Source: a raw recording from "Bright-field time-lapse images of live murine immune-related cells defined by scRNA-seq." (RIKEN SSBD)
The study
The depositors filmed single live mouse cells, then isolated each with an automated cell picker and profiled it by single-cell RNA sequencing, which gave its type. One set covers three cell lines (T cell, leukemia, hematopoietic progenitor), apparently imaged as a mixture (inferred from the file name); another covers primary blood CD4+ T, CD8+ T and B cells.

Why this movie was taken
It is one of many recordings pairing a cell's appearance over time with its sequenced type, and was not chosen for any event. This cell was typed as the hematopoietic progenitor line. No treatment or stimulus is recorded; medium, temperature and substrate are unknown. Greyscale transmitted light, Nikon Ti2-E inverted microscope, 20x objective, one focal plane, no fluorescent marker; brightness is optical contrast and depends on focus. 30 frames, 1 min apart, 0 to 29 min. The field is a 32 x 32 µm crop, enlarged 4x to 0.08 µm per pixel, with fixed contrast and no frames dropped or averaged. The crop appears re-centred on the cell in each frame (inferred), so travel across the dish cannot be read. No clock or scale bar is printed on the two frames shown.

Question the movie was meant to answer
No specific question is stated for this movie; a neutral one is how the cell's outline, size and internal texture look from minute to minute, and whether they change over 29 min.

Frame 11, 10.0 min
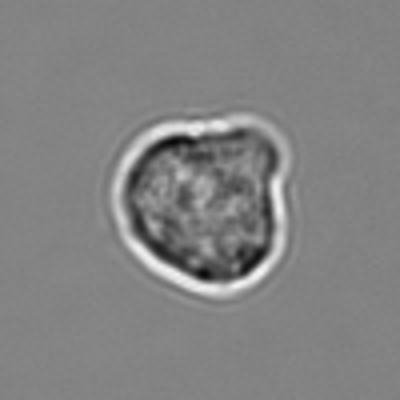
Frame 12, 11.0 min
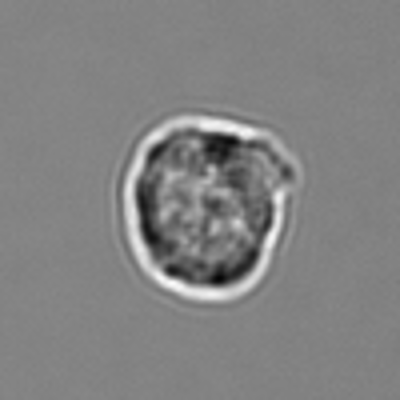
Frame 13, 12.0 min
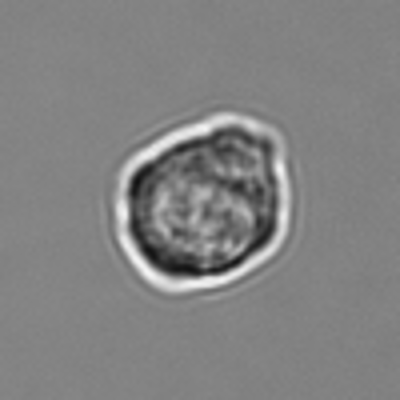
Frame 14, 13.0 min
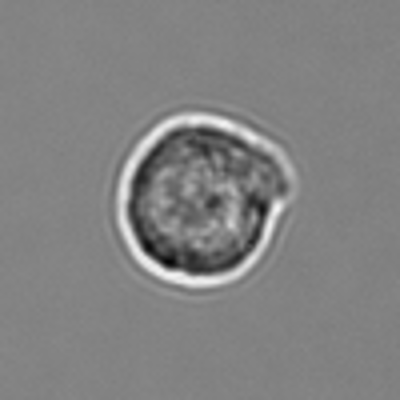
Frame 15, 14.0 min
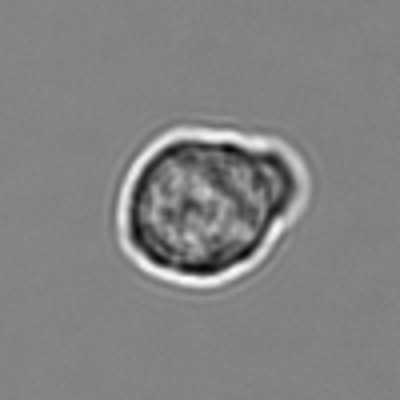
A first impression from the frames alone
Protrusion may follow a roughly 3-minute rhythm from 9 min onward. The notes treat each protrusion as a separate round, but the low-relief states are evenly spaced. The pole is flat, low or reduced to a small corner at 9, 12, 15, 18-19, 21, 24 and 27 min. A lobe, knob, cap or cone stands out between them, at 10, 13-14, 16-17, 20, 22-23, 25-26 and 28-29 min. The first 8 min do not fit: low states fall at about 2 and 6-8 min. Rounded, weakly adherent cells in other work can show repeated actomyosin shape oscillations, with cortex tearing or yielding, then rebuilding and contracting. A regular rhythm here would suggest a delayed feedback loop of this kind rather than random blebbing. Cautions: the pattern was picked by eye after the fact, 18-19 min is ambiguous, only about six cycles are present, and 1-min sampling can alias a faster cycle (for example, 1.5 min would also look like 3 min).

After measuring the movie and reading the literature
Bulging blood progenitor: three-minute rhythm not established
One mouse blood progenitor cell keeps pushing out and pulling back bulges, mostly on one side, but whether they keep a three-minute beat cannot be shown from this movie: the answer changes with how the outline is drawn, and irregular bulges filmed once a minute also look about three minutes apart.

The tests that would decide this question, fast filming and myosin inhibition, do not exist for this cell, and no other bulging progenitor was measured well enough to act as a repeat. What follows concerns one cell and about six claimed cycles.

The cell repeatedly raises a lobe, knob or cone about 1-2 um high and smooths it away. In 22 of 25 frames with a clear lobe it points into one sector of the image. This one-sided bulging is seen directly. That the lobes are blebs driven by myosin is inferred from shape.

The first reader proposed a three-minute beat from 9 min. I measured lobe height with two families of outline. No 3-min spectral band beat shuffled data in any of 18 series; the closest result, p=0.052, came after omitting one badly traced frame. Path tracing placed troughs unevenly and gave no significant timing test in 0 of 6 series. Variance-based outlines were kinder to the claim: at two settings all six troughs from 9 min on fell on multiples of three (p=0.005), and 6 of 16 series passed at least one trough test. Those p values are uncorrected, and the period and start were suggested by the same frames. Even there, the expected trough at 18 min is missing. With start, period and phase left free, the every-third-minute contrast has p=0.14-0.26, or 0.067-0.13 after repair of one lobe.

A plain reason for caution is that random values sampled once a minute have troughs three minutes apart on average (2.96), and 30% of random series give gaps about this even. In the first nine minutes multiples of three are higher, opposite to the claim, although troughs at 2, 5 and 8 min in 10 of 16 series are also three apart.

Absence of proof is weak here. A perfect rhythm was always found, but with two misplaced low frames detection fell to 19%. None of four other measured cells repeats it, yet two progenitors barely bulge and one was traced poorly.

Could the recording have made the pattern? Frames were not averaged or dropped and contrast is fixed, so processing should not create bulges. One-minute sampling can alias a faster cycle, a single plane hides out-of-plane lobes, re-centring removes travel but not rotation, and halo contrast rises at 8-10 min, near the claimed onset.

Bleb growth over tens of seconds and retraction over 1-2 min are known, as are true cortical cycles in mouse embryo cells. The best reading is ordinary irregular, one-sided bulging; a noisy cycle remains possible at about 12%, and the feedback mechanism is untested.

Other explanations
1. True but noisy cycle near 3 min: about 12%. For: trough timing in some variance outlines, nominal contrast p=0.007-0.009. Against: no spectral test passes; period and start chosen on the same frames; not reproduced by path tracing or other cells.
2. Faster cycle aliased by 1-min sampling: about 6%. For: published cortical pulses of 60-200 s (PMC8982894). Against: a strict 1.5 min cycle would give a clean 3-min peak, not seen; a variable fast period cannot be tested.
3. Focus or outline artefact making the apparent onset and rhythm: about 7%. Halo contrast rises at 8-10 min (frame sd 12-15 to about 20) and result depends on outline method. Against: lobes are plain by eye.
4. Rotation or out-of-plane lobes: not separable in a single plane; may contribute to any of the above.

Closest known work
Nearest opened: PMC8982894, periodic cortical contraction waves in mouse embryo cells, 80-150 s, with spectral peaks from 5 s sampling; it cites 60-200 s for pulsed contractions. Same: cortical cycles on this time scale. Differs: embryo cells, true spectral peaks, fast sampling.
PMC4632591 (opened): bleb expansion-retraction cycle model, retraction 1-2 min. Same: repeated bulge cycle. Differs: model, no clock in blood progenitors.
PMC9337749 (opened): bleb review, consecutive and directed blebs. Differs: no clock.
PMC4709586 (opened): actomyosin droplet with non-periodic repeated deformation. Differs: in vitro, seconds.
PMC4328143 (search abstract only): stochastic contractility-driven switch to stable blebs in zebrafish progenitors.
Paluch 2005, PMC1366569 (could not be opened; title from the reference list): cortical breakage triggers shape oscillations in cells; the first reader's mechanism; periods not checked.
Left as new: nothing established; at most one progenitor with irregular, one-sided bulging.

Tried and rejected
First script returned nothing. Loose local-variance outline snagged on diffraction ripples; circle fit was unstable. Path tracing is wrong at 0 min and cuts the faint lobe at 26 min, so 26 min was raised by hand, omitted, and measured from a variance outline. Variance outlines with opening-based lobe height were added at thresholds 12-24 and not checked by eye frame by frame; at 24 the measure collapses at 0 and 6 min. They favour the rhythm more than path tracing does, and are reported for that reason. No correction across the many variants was made. Leukemia movie not traced (long tail and dark knob). One earlier lymphoblast-oscillation query found nothing relevant; no searches remained.

